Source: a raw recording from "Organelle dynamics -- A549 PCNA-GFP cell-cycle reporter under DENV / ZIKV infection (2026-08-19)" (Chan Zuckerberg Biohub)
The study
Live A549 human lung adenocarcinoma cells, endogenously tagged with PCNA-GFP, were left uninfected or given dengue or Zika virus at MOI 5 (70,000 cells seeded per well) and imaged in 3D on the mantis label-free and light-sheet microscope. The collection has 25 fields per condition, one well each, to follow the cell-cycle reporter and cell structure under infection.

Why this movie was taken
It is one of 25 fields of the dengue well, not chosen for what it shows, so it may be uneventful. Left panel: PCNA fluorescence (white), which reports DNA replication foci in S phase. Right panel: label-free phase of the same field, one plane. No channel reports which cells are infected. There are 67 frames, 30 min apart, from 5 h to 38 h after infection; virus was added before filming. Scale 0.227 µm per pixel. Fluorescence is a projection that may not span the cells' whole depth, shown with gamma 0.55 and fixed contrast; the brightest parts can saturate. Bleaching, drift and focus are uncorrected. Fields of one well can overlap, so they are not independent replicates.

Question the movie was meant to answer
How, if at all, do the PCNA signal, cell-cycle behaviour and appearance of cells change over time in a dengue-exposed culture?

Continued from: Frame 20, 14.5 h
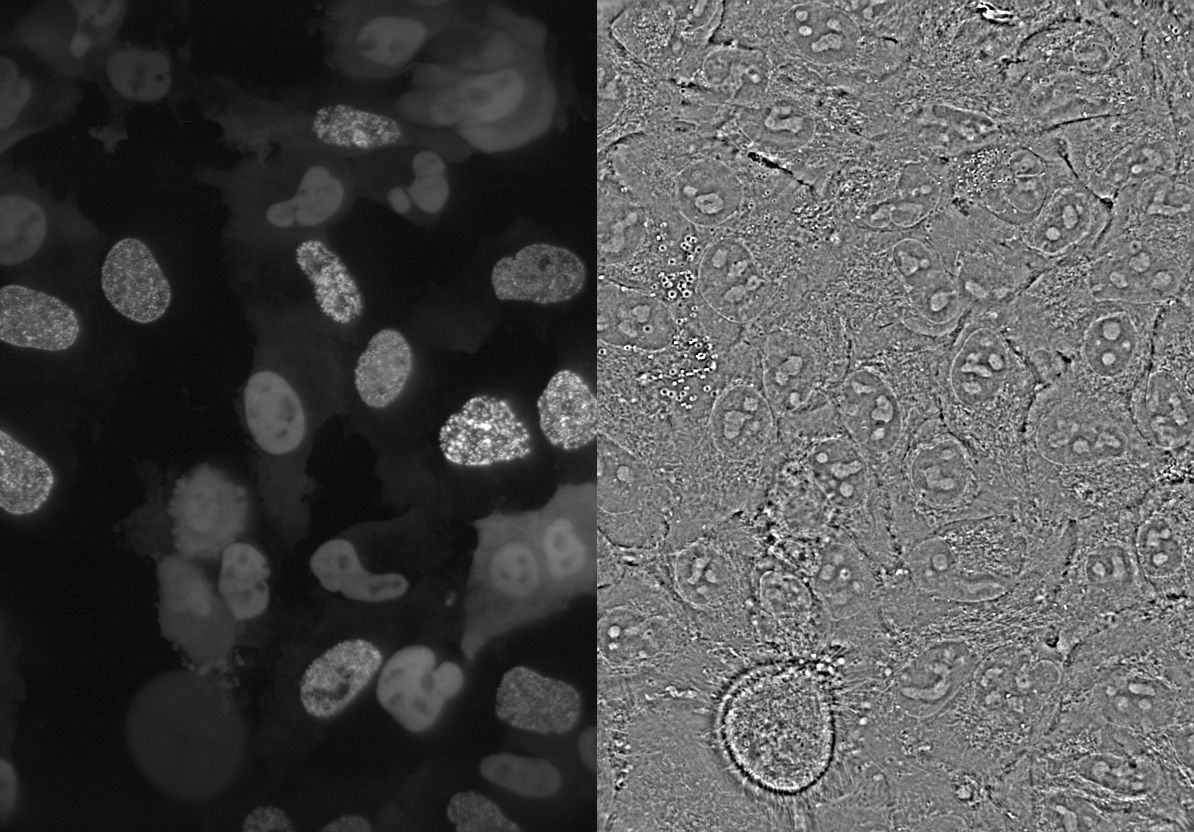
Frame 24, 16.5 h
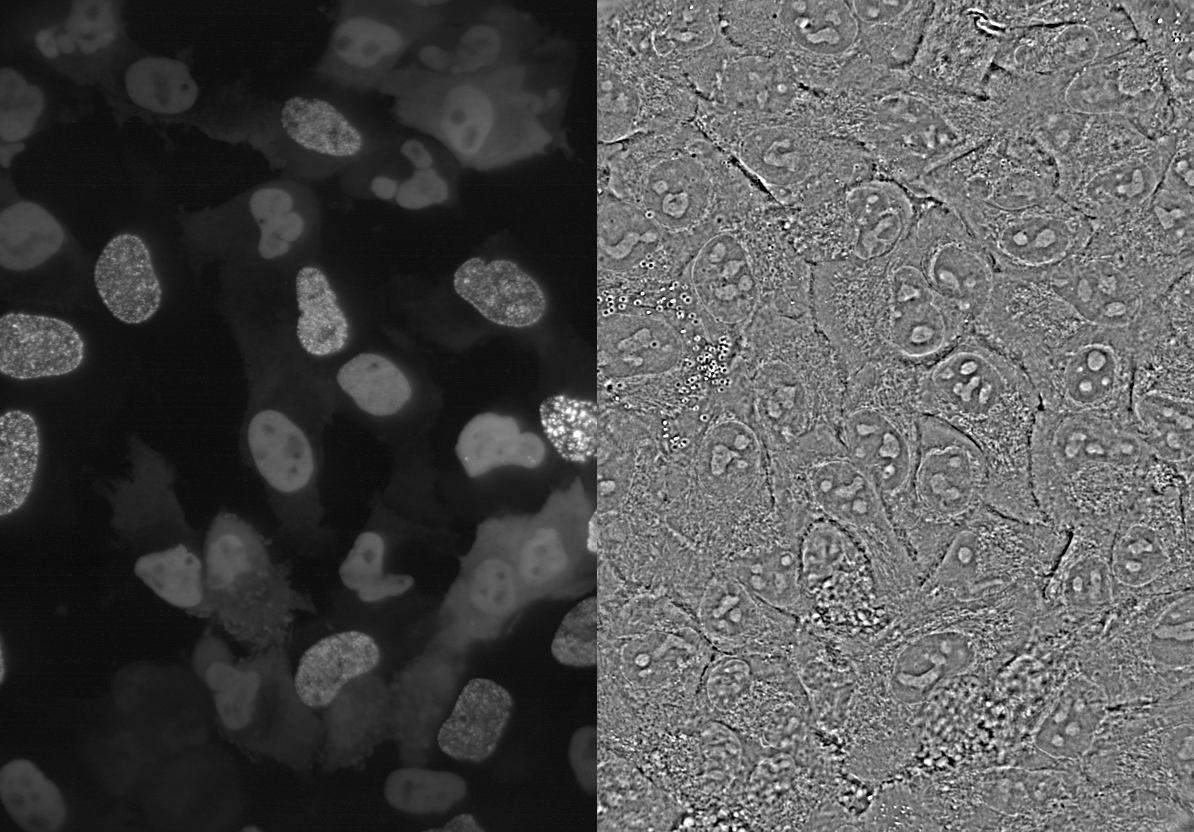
The culture finishes two more mitoses, and S phase ends in two different ways. The large ball at lower left has become at least two blebbing bodies by 15.5 h, which flatten while their PCNA stays dim; overlap hides the final count. The heart-shaped nucleus loses its boundary between 15 and 15.5 h as its cell rounds up, confirming G2; by 16.5 h two dim, spreading daughters lie in its place.

The bright right-hand nucleus gathers PCNA into fewer, larger foci at 15.5 h. By 16 h these shrink to small dots in an even nucleoplasm, and almost none remain at 16.5 h. This is the usual exit: PCNA granularity normally peaks at the end of S [PMC5464964]. The central oval nucleus differs. Its fine speckles, present for only about 4 h, drop to an even signal between 15 and 15.5 h with no coarse stage. Late replication cannot have been completed normally in view, so replication may have stopped early, unless this was residual DNA copying or repair. One nucleus cannot implicate dengue, but exits followed in uninfected fields coarsened first.

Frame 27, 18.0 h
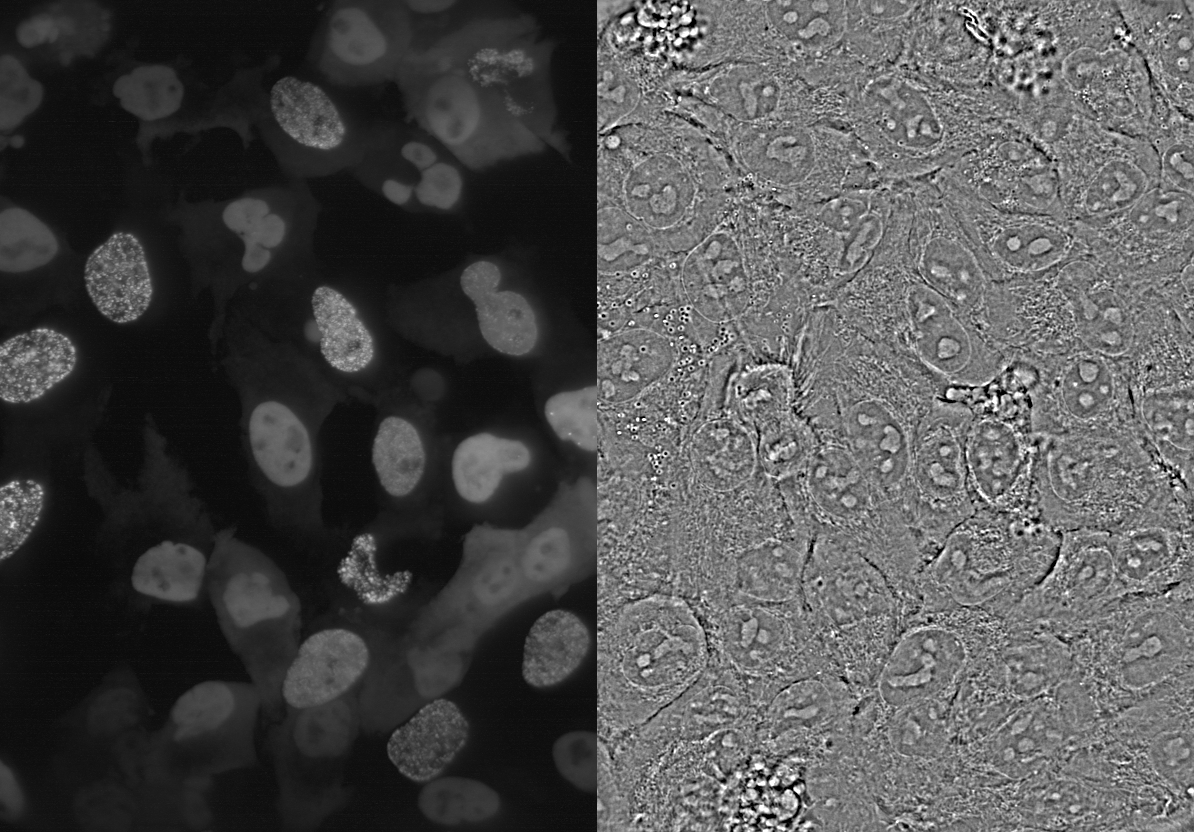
A second replicating nucleus loses its foci without finishing visibly, while two misshapen nuclei load PCNA. The upper-right speckled nucleus is nearly even by 17.5 h and shows two connected lobes; it never reached the few-large-foci stage that precedes S exit in uninfected fields. The central oval nucleus, which faded the same way by 15.5 h, regains only faint texture at 18 h. Replication may be stalling in these cells.

The upper-right cell with cell-wide PCNA forms ragged clusters of foci by 17 h and keeps them. The bent central nucleus, the former dumbbell, is even at 17.5 h but packed with coarse foci by 18 h. It was born at about 7.5 h, so an S-phase start after some 10 h of G1 is the simplest reading. A bent nucleus in an uninfected field does the same, although repair or envelope rupture is not excluded.

Ordinary cycling continues: the right-edge nucleus drops from large late-S foci to a few dots within half an hour, and a cell without detectable PCNA-GFP forms a metaphase-like plate at 17.5 h and divides by 18 h. Granular, blebbed clusters appear at the margins from 17.5 h and could be dividing or dying; infection cannot be assigned.

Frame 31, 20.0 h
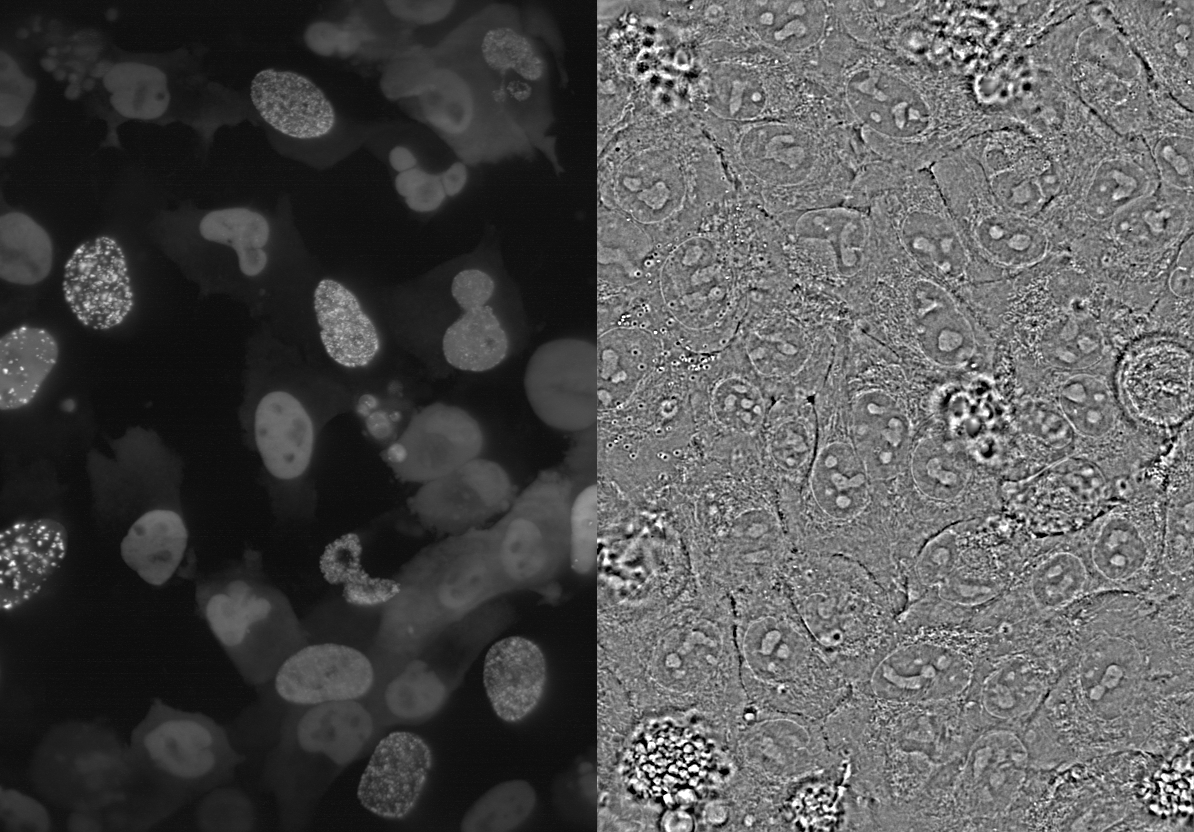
The clearest event is the first well-resolved cell death here. The oval nucleus at centre right, which had lost its S-phase foci hours earlier and regained only faint texture, collapses into a compact bright ball by 18.5 h and breaks into small, often ring-like bodies by 19 to 19.5 h. Phase shows the cell becoming a blebbed cluster. Nuclear collapse and fragmentation this fast suggest apoptosis, although no caspase or membrane marker confirms it. The clusters at the upper left and bottom persist without resolving into daughters, which now favours dying over dividing, but infection as the cause remains unproven.

Its bright, lobed neighbour instead rounds by 18.5 h and splits by 19 h. The right-edge nucleus loses its last dots by 19 h and its cell is rounded at 20 h, again implying a G2 of about an hour. A left-edge nucleus drops to scattered late-S dots. The lower oval nucleus is different: its foci dim to a nearly even signal by 18.5 h without coarsening, another unfinished-looking S phase.

The bent nucleus keeps its foci for two hours, and the upper-right ragged one gathers into a speckled oval beside a small separate body. Sustained loading favours replication, though repair remains possible.

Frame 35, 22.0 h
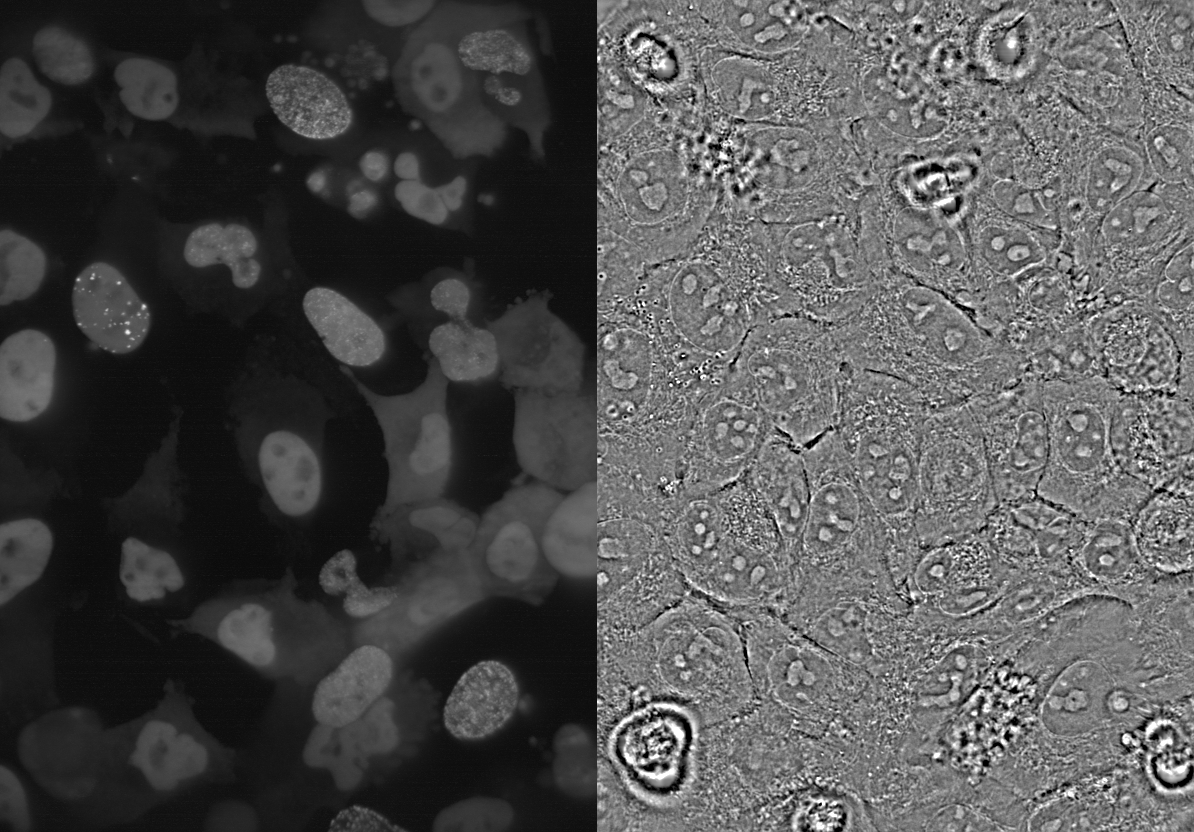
Late replication closes in three left-hand cells, while two other nuclei lose their foci without a late stage. The lower-left nucleus sheds nearly all its many large foci within half an hour by 20.5 h, the left-edge one loses its last dots, and the upper-left one coarsens at 20.5 h, then keeps only scattered dots, probably its last late replicons. In contrast, the upper central oval nucleus goes from fine speckles at 21 h to a faint texture at 22 h, and the bent nucleus's foci also dim. Neither coarsens first, so stalled or abandoned replication fits better than normal completion.

The lobed left-central nucleus, a daughter of the 11 to 11.5 h division, gains patchy foci by 20.5 h, probably S entry after about 9 h of G1 despite its deformation. The rounded right-edge cell splits into two blebbing daughters by 20.5 h, which then flatten.

The fragmented apoptotic cell shifts about, then lies beside another nucleus at 22 h, so it has probably detached. Several granular corpses become smooth-rimmed bodies, perhaps swelling as membranes fail in secondary necrosis, though no permeability marker tests this.

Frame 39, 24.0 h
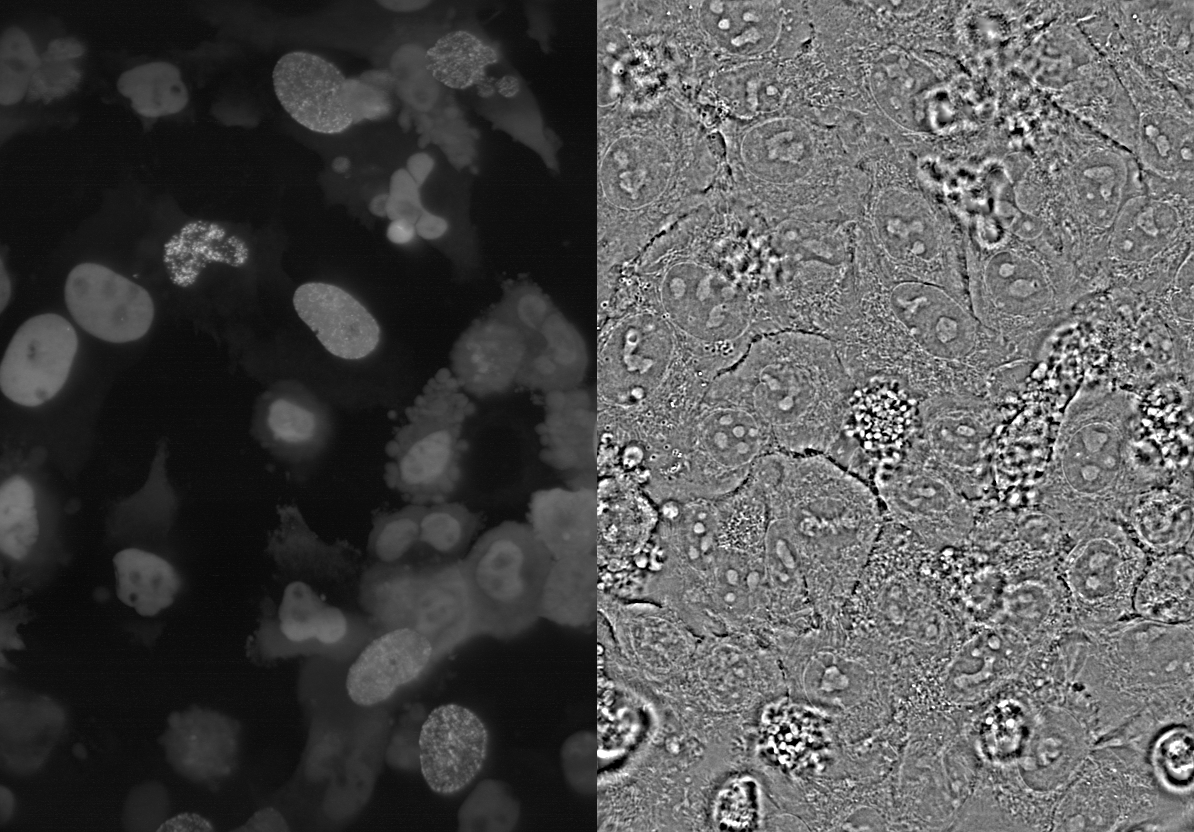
Cell death now becomes a prominent process, with four labelled cells collapsing within two hours. At centre right, the two-lobed nucleus, which had lost its foci by 17.5 h, breaks into bright bodies by 22.5 h. The narrow-necked bent nucleus collapses at 23 h, only about 5 h after loading its PCNA, and a lower-left nucleus follows by 23.5 h. The central oval nucleus, even since 5 h and never speckled, is intact at 23 h and shrinks to a compact mass by 24 h, so death also takes cells that were not replicating. Each cell becomes a blebbed cluster. PCNA stays in condensed nuclei or fragments rather than first spreading cell-wide, which favours apoptosis over mitosis. Another cell blebs by 24 h around an intact nucleus, so its fate is open.

Survivors still cycle: the upper-left nucleus loses its last dots by 22.5 h, a rounded right-edge cell splits, and unlabelled cells form metaphase-like plates at 22.5 and 24 h. The lobed left-central nucleus, whose patchy foci had faded, loads intense clumped PCNA at 23.5 to 24 h, either replication resuming or repair. Death on this scale is absent from uninfected fields at this age, so dengue could contribute, though no marker shows which cells are infected.

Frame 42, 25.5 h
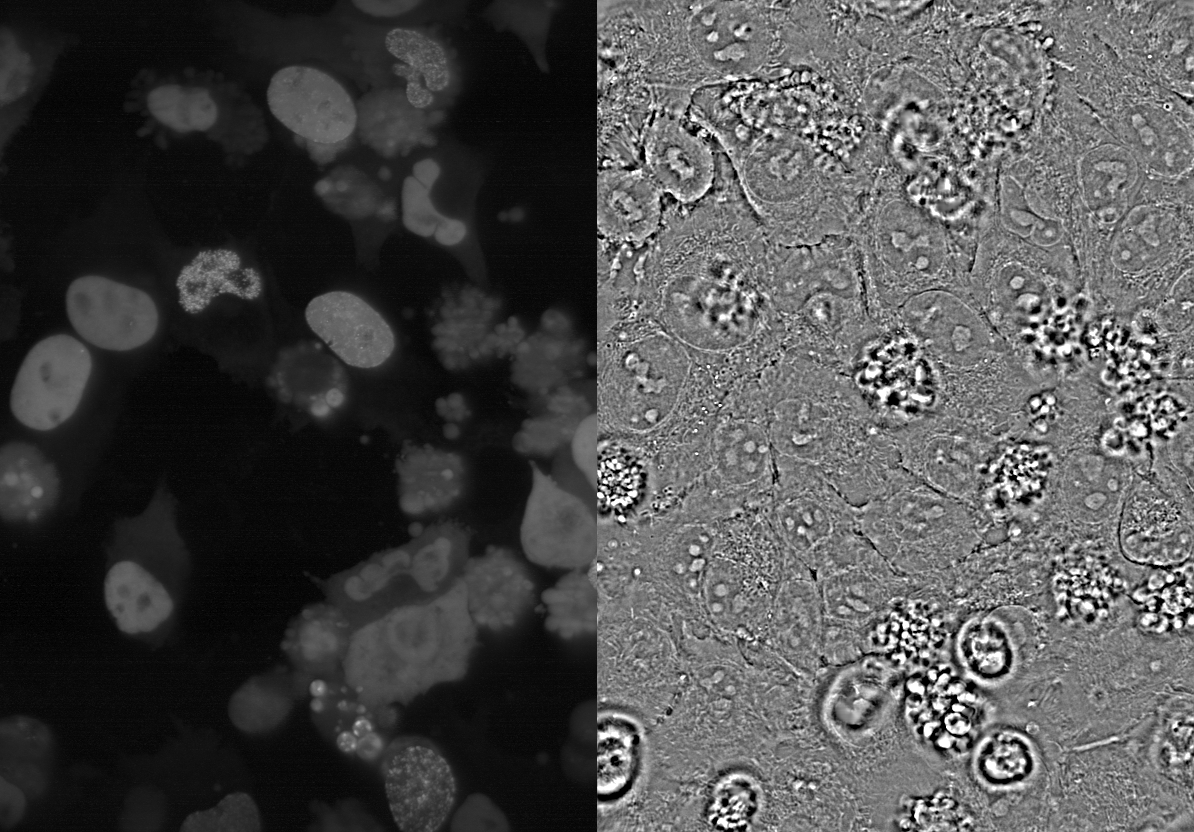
Apoptosis-like death spreads. The lower oval nucleus, which lost its S-phase foci by 18.5 h and carries only faint texture at 24 h, has shrunk and turned patchy as its cell blebs at 24.5 h, and by 25 h it is bright rounded bodies. It had therefore stopped visible replication about 6 h before it died. The compact central nucleus fragments by 24.5 h, and two blebbing cells whose nuclei were still whole at 24 h also become granular clusters. In the left-edge cell, bright fragments give way to diffuse PCNA, perhaps leaking from failing nuclear remnants. An upper-left cell begins blebbing at 25.5 h.

The upper oval nucleus, strongly speckled until 23.5 h, is almost even by 25 h. It skipped the coarse late-S stage, so it too may have stalled rather than finished. The lobed left-central nucleus keeps clumped PCNA without collapsing.

Most dying cells carry PCNA-GFP, while many unlabelled neighbours stay flat. Light on tagged cells is not a sufficient cause, since tagged cells in uninfected fields filmed the same way mostly survive; tagging could still sensitise cells to infection.

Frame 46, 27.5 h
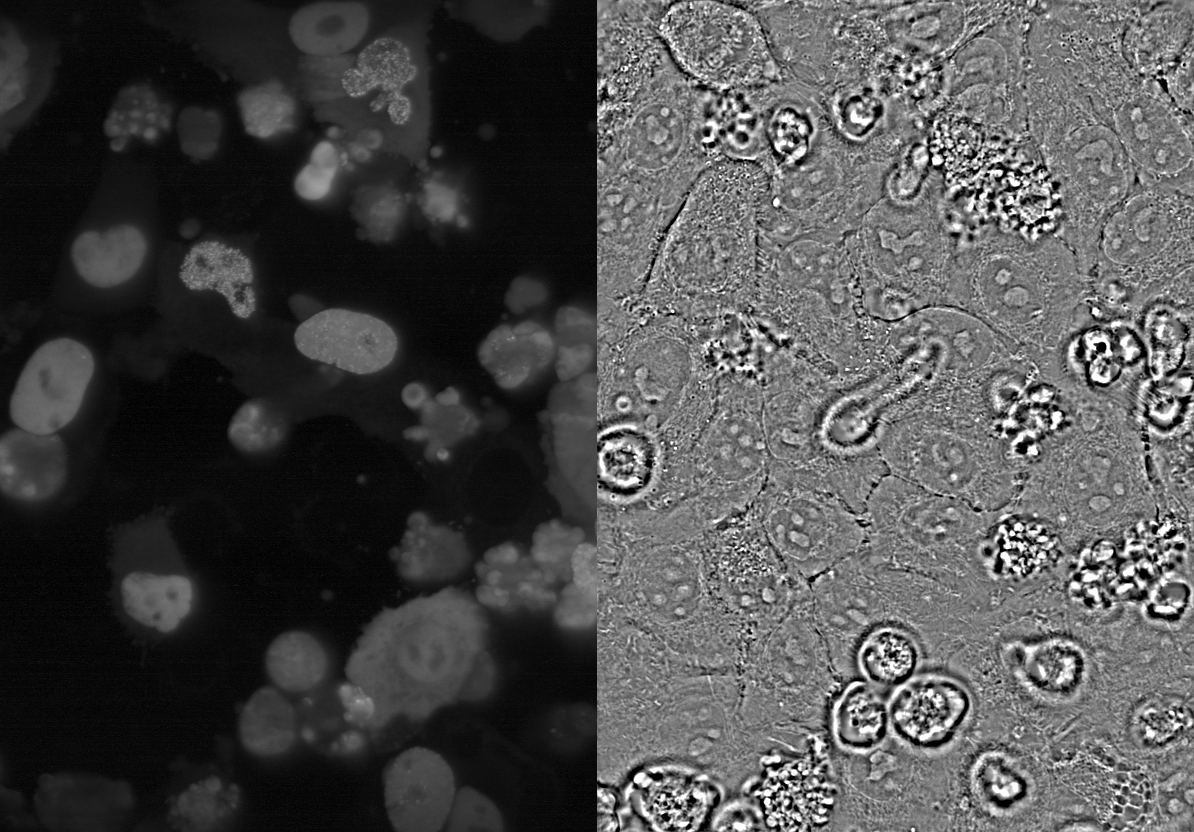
Apoptosis-like collapse continues, now taking three more PCNA-labelled cells as well as the upper-left blebbing cell, whose nucleus fragments by 26 h. The upper oval nucleus, nearly even at 25.5 h, regains modest foci at 26 h, shrinks as its cell retracts by 26.5 h, and is compact bright bodies by 27 h. This is the third nucleus followed here that lost fine foci abruptly, skipped the late-S pattern and died within about 3 to 6 h. The regained foci could be restarted replication or repair at damaged DNA. The smooth multilobed nucleus at upper right and the irregular one above the large lower cell are still intact at 26.5 h but collapse by 27 h, so execution fits within one frame interval.

The bottom nucleus loses its foci by 26.5 h and stays even. The lobed left-central and ragged nuclei keep theirs.

Several lower corpses become smooth and round with diffuse PCNA, supporting secondary necrosis. The central corpse stretches toward the surviving oval nucleus, perhaps as a swollen bleb or through a neighbour's pull. Dengue remains unproven as the cause in any single cell.

